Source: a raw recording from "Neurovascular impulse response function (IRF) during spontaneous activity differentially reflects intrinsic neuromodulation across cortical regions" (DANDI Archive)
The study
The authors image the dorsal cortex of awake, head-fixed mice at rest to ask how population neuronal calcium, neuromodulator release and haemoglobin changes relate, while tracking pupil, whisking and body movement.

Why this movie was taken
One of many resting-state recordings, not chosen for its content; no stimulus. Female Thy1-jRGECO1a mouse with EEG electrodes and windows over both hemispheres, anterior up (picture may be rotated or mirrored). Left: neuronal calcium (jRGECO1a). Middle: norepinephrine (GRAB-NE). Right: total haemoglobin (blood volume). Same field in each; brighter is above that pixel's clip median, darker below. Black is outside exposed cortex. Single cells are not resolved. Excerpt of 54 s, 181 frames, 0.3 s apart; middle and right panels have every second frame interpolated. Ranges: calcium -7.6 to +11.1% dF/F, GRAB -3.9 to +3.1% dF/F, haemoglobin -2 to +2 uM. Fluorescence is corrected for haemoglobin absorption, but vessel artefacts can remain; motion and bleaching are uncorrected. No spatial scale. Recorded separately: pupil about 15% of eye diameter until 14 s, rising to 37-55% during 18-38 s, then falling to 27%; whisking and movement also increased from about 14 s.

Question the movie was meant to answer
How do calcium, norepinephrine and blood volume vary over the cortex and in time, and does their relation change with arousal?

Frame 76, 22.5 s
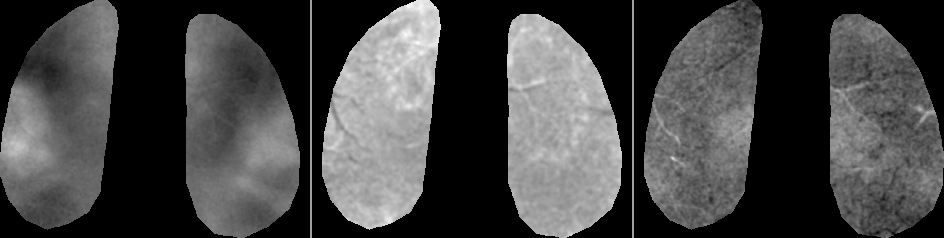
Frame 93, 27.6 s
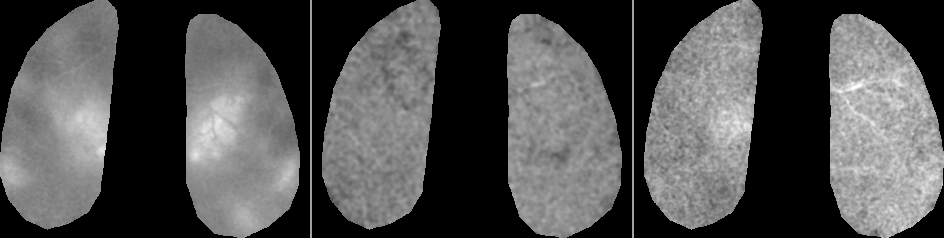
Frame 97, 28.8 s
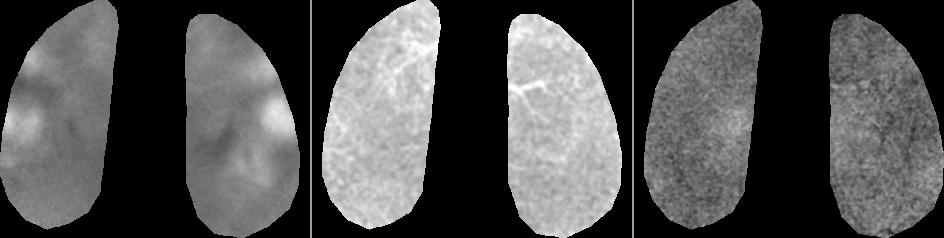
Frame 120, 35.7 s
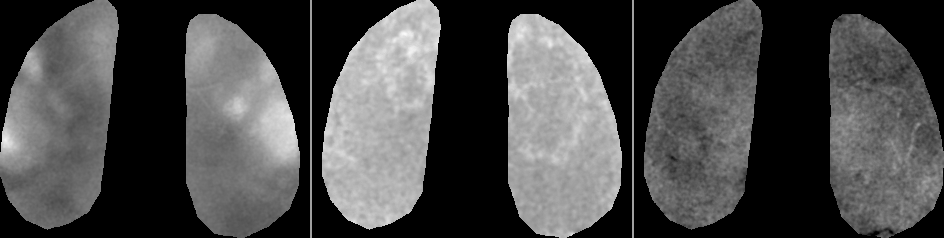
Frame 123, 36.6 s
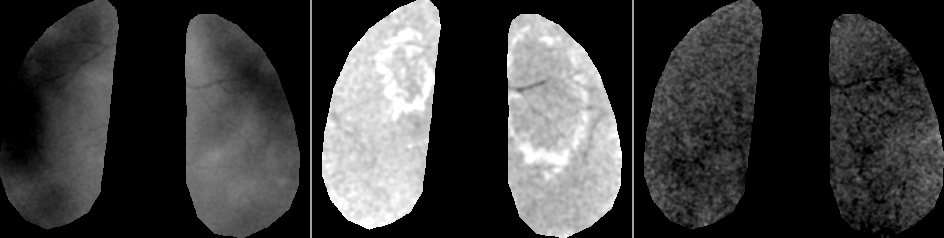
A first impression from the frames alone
Repeated aroused-state sequence: lateral burst, then calcium silence, a GRAB-NE peak and a blood-volume trough. Seen: while the pupil is wide, lateral bursts at about 22.2, 25.2-25.5, 28.8 and 35.7 s are each followed within about 0.6-1.2 s by broadly bright GRAB-NE with low blood volume (23.1, 25.8-26.1, 29.1-30.0, 36.6 s). Lateral and anterolateral calcium is deeply low at 23.1 and 36.6 s and partly low at 26.1 s. The link reverses before arousal: the 5.4-5.7 and 7.5 s bursts occur while GRAB-NE is low and anterior blood volume is raised. The notes treat bursts and global GRAB-haemoglobin swings separately. Inference: both may belong to one recurring brainstem or movement event, such as a whisking bout or breath, that drives lateral cortex and then locus coeruleus output and vascular tone. The 29.1 s case fits less well because one lateral area fires again, and four events could align by chance.

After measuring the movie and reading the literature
Norepinephrine-blood volume mirror; lateral-burst trigger not replicated
In one awake mouse four brief dips in cortical blood volume coincided with norepinephrine-sensor peaks and came just after bursts at the side of the cortex, but blood volume was already falling before those bursts peaked and the burst link was at chance in four other recordings, while the sensor-blood opposition was significant in four of five recordings with a working sensor.

Limits first. The proposed cause, one brainstem or movement event, cannot be tested here: movement and whisking come as 2 s means, and no breathing or EEG is supplied. The test that could be run, repetition in other recordings, came out at chance in 4 of 4.

What is seen. In the aroused part of this clip, 4 of 4 named lateral calcium bursts are followed by a blood-volume trough, a norepinephrine-sensor peak and low lateral calcium. Sliding the four times ranks the alignment in the top 1.5-3 %, and the lateral signal before deep troughs is higher than chance (p=0.01, n=5). So the association in this clip is more than a reading error. But the events were picked after looking, three are spaced 3.3 s apart on the clip's own 0.3 Hz rhythm, and two other aroused bursts, at 20.1 and 33.9 s, fail.

The order is not burst first. In 4 of 4 events blood volume is already falling in the last sample at or before the burst peak, and lateral calcium correlates best with blood volume 0.6 s earlier. Sampling at 0.6 s limits finer ordering. The reported reversal before arousal is a different slow baseline with a flat burst response.

Other movies. Aroused-state hits in the other four calcium clips total 11 of 24, about 9.5 expected. One of them, Thy1_306, is mildly favourable (7 of 13); the other clip of the same mouse is not (1 of 3).

What does recur is opposition of GRAB and blood volume: 4 of 5 active-sensor clips, absent in Thy1_288 and not significant in the single mutant clip. Is it absorption left in the green channel? Probably not all: the mutant's global slope is near zero, and the fast GRAB map resembles the sensor's slow map, not the blood map, in the main clip. Against that, the mutant shows strong local correlations of both signs, fast-slow agreement is poor in the other clip of this mouse, and the haemoglobin correction could shape this relation. Small motion, below about 0.25 px, is not excluded.

The nearest known work is the dataset's own abstract: NE, with associated vasoconstriction, explains blood-volume changes that calcium misses at high arousal. The full paper was not found. Only the lateral-burst timing would be new, and it did not replicate.

Verdict: visible alignment in one clip, known NE-blood opposition in most active-sensor clips, no support for a burst-led sequence. A shared slow tempo without a causal burst is my preferred reading (about 0.55), a common unrecorded driver the main rival (about 0.25). Complete 10 min runs with 10 Hz behaviour and respiration would decide.

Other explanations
A. One movement, breath or autonomic event drives lateral burst, NE and HbT fall together: about 0.25. For: 4-event alignment, p=0.01 in the main clip, HbT fall starting about with the burst, raised movement in this epoch; other3 lateral calcium correlates with GRAB 1.2 s later (r=0.24). Against: chance in 4 other movies; other2 has no such GRAB lag and other6 a negative one; whisking is published to raise HbT (PMC7758068). Untested for lack of fast behaviour.
B. A burst-to-NE-to-constriction chain: about 0.1. Against: HbT falls before 4 of 4 burst peaks and slightly leads GRAB (-0.39 with HbT 0.6 s earlier, -0.11 later).
C. Absorption left in GRAB: as partial contributor about 0.5, as all of the mirror about 0.1 (overlaps the others). For: zero lag, vessel patterns, local mutant correlations of either sign. Against: mutant global slope -0.07 % per uM against -0.91 main and -2.1 other6. Only one mutant movie, from another mouse strain, so the control is thin.
D. Motion or lamp fluctuation: under 0.1. The large right vein's contrast follows HbT 0.6-1.2 s later (r=0.56, 0.54), but it also correlates -0.54 with a 0.6 s lead, as a rhythm would, so this is weak; motion below about 0.25 px is not excluded.
E. The calcium low is the end of or rebound from a large medial activation (16-21 s, 33-35 s): plausible for 23.1 and 36.6 s, compatible with any of these.

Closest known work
Nearest opened: the dataset record, same data; NE needed to explain haemodynamics at high arousal. Left as new: only the lateral-burst timing, which does not replicate here.
PMC11209646 (opened in passages): widefield voltage and haemodynamics against pupil; haemodynamics negative in frontal medial/motor areas. Differs: no NE sensor; no burst-led sequence in passages read.
PMC12516802 (review, opened in passages): LC-NE can constrict and lower blood volume or flow. Differs: mostly stimulation or lesion under anaesthesia.
PMC7758068 (opened in passages): whisking raises HbT; constriction upon waking. Differs: no NE sensor; opposite sign for whisking.
PMC8802326 (opened in passages): body movement, respiration and pressure affect haemodynamics.
PMC11177117 (opened in passages): jRGECO1a gives 3-9 % of the 470 nm signal; that leak is positive and cannot make GRAB peaks during calcium lows.
PMC10238096, PMC5105162 (abstracts only): noradrenergic axons track pupil.

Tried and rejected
Burst-triggered averages by pupil: nominal effect only in 5 aroused main-clip bursts. Trough-triggered averages: no preceding burst in the mean in 5 calcium clips; the tolerant version does find one in main (p=0.01) but not in others (p=0.60, 0.41, 0.85, 0.13). Hit rates at two thresholds and in aroused time: at chance outside main. Positive control: the trough-triggered pipeline sees the GRAB rise in main and other6; the hit detector marks all four named main events in aroused time. The mutant's trough-triggered GRAB rise is small, near the edge of its null, which keeps residual absorption open.
Excerpting and processing: a 54 s excerpt with high-passing can make a few rhythm cycles look like a repeated sequence; GRAB and HbT are sampled every 0.6 s with interpolated frames, so order below 0.6 s is not resolved (aroused hits in a check used real samples; a check hits included interpolated ones); calcium is every third 10 Hz frame without averaging; the haemoglobin correction could itself create or hide GRAB-HbT correlation.

